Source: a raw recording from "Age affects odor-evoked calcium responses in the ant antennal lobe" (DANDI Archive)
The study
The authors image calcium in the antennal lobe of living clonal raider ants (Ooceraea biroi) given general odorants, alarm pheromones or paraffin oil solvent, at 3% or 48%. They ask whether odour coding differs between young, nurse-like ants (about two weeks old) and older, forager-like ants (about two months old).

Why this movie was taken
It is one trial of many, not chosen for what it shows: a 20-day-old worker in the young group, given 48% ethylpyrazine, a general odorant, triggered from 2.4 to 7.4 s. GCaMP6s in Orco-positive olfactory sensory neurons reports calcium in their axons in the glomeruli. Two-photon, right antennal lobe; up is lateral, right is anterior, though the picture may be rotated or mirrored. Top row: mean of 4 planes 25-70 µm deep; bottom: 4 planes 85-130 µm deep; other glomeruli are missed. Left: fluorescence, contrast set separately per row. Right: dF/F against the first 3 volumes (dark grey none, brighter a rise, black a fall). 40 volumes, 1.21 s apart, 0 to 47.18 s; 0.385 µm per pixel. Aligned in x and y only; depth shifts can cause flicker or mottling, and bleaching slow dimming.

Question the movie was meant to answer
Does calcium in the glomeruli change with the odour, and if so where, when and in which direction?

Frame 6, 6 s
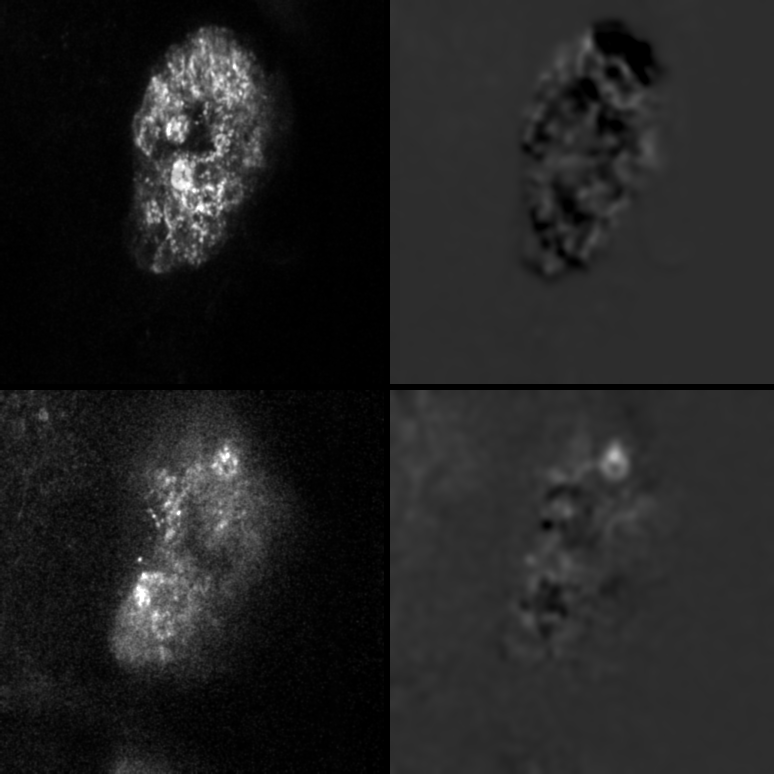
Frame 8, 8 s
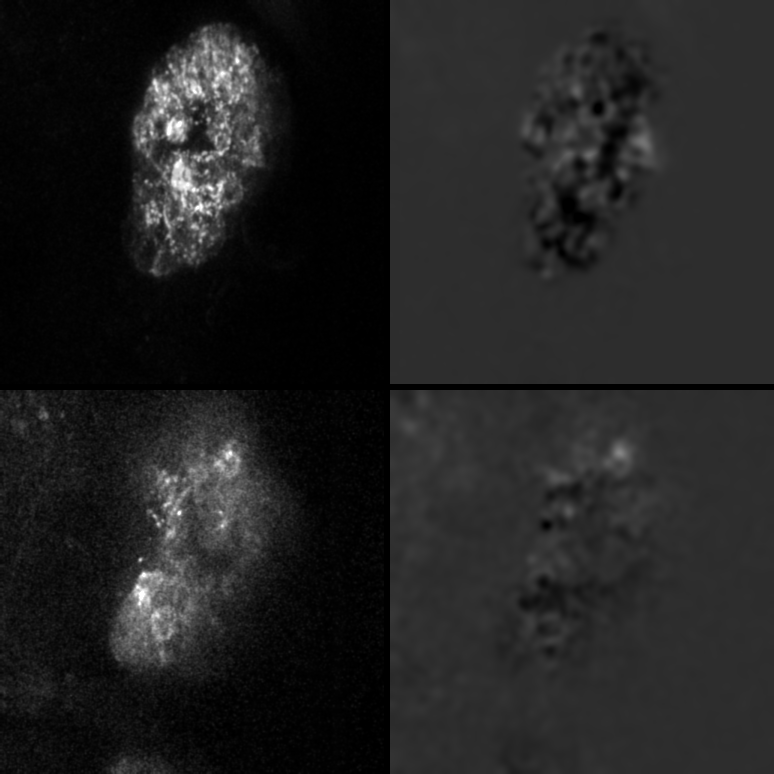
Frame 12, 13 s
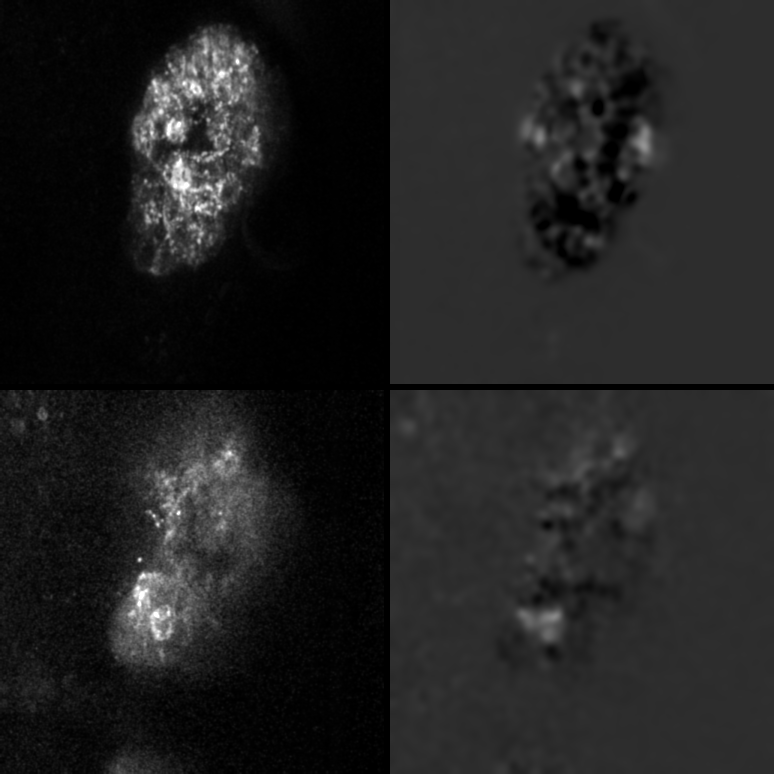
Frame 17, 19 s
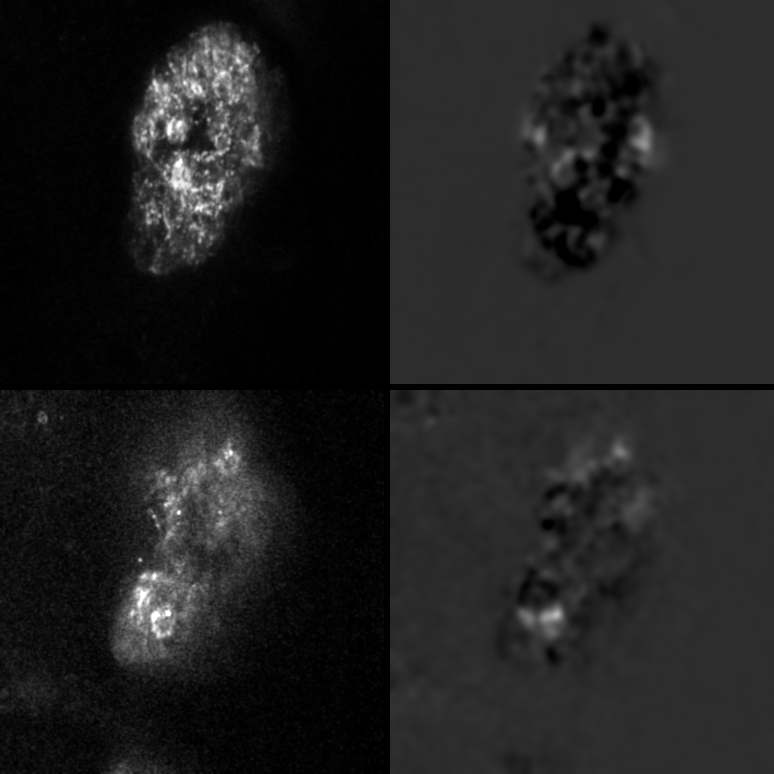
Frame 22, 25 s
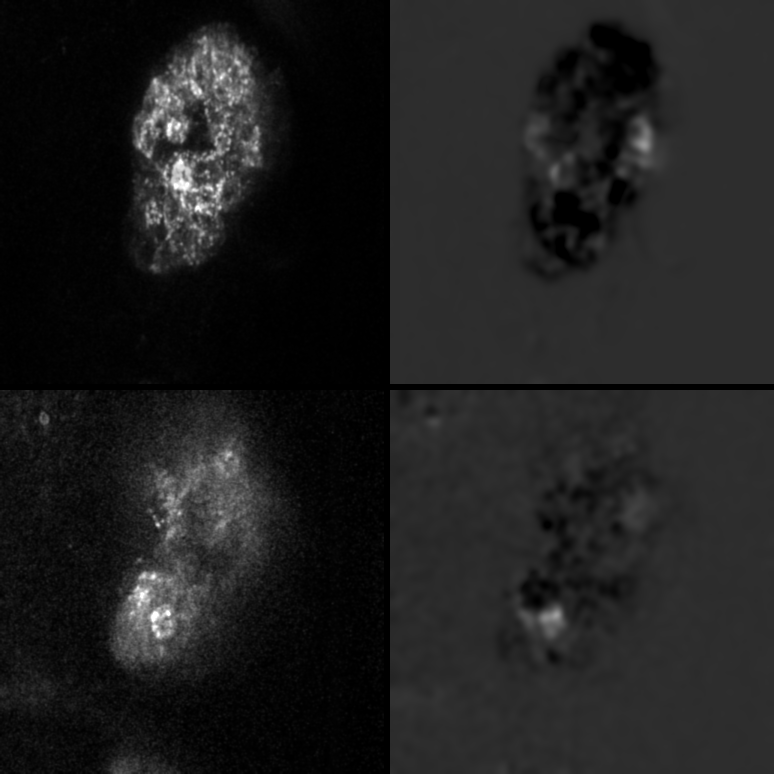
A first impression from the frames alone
Sensory-axon calcium outlasts the odour by about 40 s. The anterior patch starts rising at about 6 s, plateaus near 50% dF/F and is still about 40% up at 47 s. It hardly changes during the depth jumps at 25, 30, 36 and 42 s, when the lateral deep glomerulus loses its rise. GCaMP6s normally decays within seconds once firing stops. By the notes, the rise was equally long in a second ethylpyrazine trial without jumps, and after ethanol the responses had mostly subsided by about 19 s. Lingering odour, tonic after-firing or slow calcium clearance could cause it; choosing among them is inference.

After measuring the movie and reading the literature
Smell response outlasting the odour pulse in ants
In one young ant, a patch of smell-sensing nerve endings brightened slowly after a 5-second puff of ethylpyrazine and was still bright about 40 seconds later in both trials examined, but the long tail was weaker or missing in two other ants and its cause was not tested.

Two tests that the causal claim needs were not possible: odour concentration (or firing) at the antenna, and a solvent trial, none of which could be opened. One result also came out against a general claim: the long tail was clear in 1 of 3 ants, ambiguous in one and absent in one.

What is seen. A worker got 5 s of 48% ethylpyrazine while calcium was imaged in the terminals of its sensory neurons. A small anterior patch reached half its rise at 8.5 s, just after the valve closed at 7.4 s, peaked at +61% at 17 s and was +36% at 45 s, while the lobe dimmed about 15%. A second trial in the same ant, without depth jumps, gave +66% at 18 s and +39% at 45 s. On depth-matched frames the upper part of the patch keeps 57-84% of its peak raw and 75-104% after two corrections. It barely answered ethanol in the same ant, so drift or bleaching is not the main cause. The patch is a mixture: the lower part is quicker, shared with ethanol, and moves with depth. Averaging four planes can blend neighbouring glomeruli, so its decay is not that of one pure glomerulus.

Elsewhere. A slow anterior rise appeared in 4 of 4 ethylpyrazine movies, matched by position. In rec_16040368 the tail was 42-44% of peak raw; in rec_16036045 it was at or below baseline raw, 3-31% corrected. The site was silent to an alarm pheromone in 1 of 1 movie.

What is untested. Ethanol, with the same valve timing, peaked at 7 s; ethylpyrazine climbed for about 10 s after shut-off, which suggests continuing drive. My preferred inference is lingering odour acting on a sensitive glomerulus. Against lingering odour alone, a posterior patch decayed in the same two trials. Tonic firing could explain that. Slow calcium clearance is weakened by the late peak, but not removed: corrected ethanol traces in the shared part also keep 19-52%.

Known work. The source paper, in the parts I read, counts ethylpyrazine responses but gives no time course for a responding glomerulus. In flies, strong odours already give calcium in sensory terminals that outlasts the pulse (PMC4994068), over seconds. What is left as new is the length of the tail, in one ant. It is an ordinary kind of effect, and odour must be measured before a biological claim.

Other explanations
1. Tonic after-firing or persistent receptor activation with odour gone, about 22%: fits the glomerulus-specific duration (anterior upper against posterior); untested electrically. 2. Slow calcium accumulation, clearance or indicator buffering in terminals, about 13%: known in fly terminals at high dose; the late peak argues against it as sole cause, but corrected ethanol traces also keep a tail, which leaves it open. 3. Depth drift or bleaching correction, about 4%: main settles at a different depth after frame 5 (late frames correlate about 0.98 with each other and 0.75-0.91 with baseline), which may inflate the size; the raw tail in the jump-free trial (0.45, baseline correlation 0.93) cannot come from bleaching, which lowers it, but slow undetected depth drift is not fully excluded. The central bright glomerulus creeps up to the end and may be such drift. 4. Network disinhibition, about 1%: untested.

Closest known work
Nearest, opened in passages: PMC4994068. Fly sensory neurons at high odour concentration fire after a 1 s pulse and their presynaptic GCaMP6f signal is 'dramatically sustained' compared with terminal voltage. Same: sensory terminals, strong odour, calcium outlasting the pulse. Differs: seconds, odour measured by photoionisation detector, voltage recorded. Left as new here: an ant glomerulus, ethylpyrazine, and a tail of about 40 s, in one ant. PMC5960692 (opened in passages): fly receptor axons show on, off and prolonged post-odour calcium by odour; in most glomeruli positive responses return to baseline within 20 s with near-rectangular odour pulses. PMC11265976 (opened): same dataset; slower 3-hexanone decline in PGb of old ants. PMC3499765 (abstract opening only): fly sensory dynamics depend on receptor. PMC12758820 (abstract opening only): delivered concentration depends on evaporation and device. PMC10334690 (tried as the earlier ant imaging paper) is not in the open collection, unread.

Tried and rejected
Depth, bleaching and averaging artefact: rejected as main cause by the jump-free trial, disc null, ethanol registration and depth-matched frames with three normalisations. The movie averages 4 planes 15 um apart and aligns only x and y, so neighbouring glomeruli in depth can mix, and size and decay are not those of a single plane; averaging cannot create a rise absent after ethanol, but could merge a fast and a slow glomerulus, as the two-part patch suggests. Residual signal from an earlier trial: baseline relative to lobe is 0.58, 0.44, 0.69, no interpretable pattern; trial order unknown. Saturation: at most 0.13% of pixels in frames checked. A posterior spot in rec_16036045 (raw 0.52 late, 7-px disc) also stays high but flickers with depth, so was not counted, nor was the spot in rec_16040368 at (142, 248). Deep maps not used. Script in a check stopped before finishing the alarm-pheromone movie; a check did it. A check print was cut before that movie. Search quota ended at a check, so 'not found' is limited.

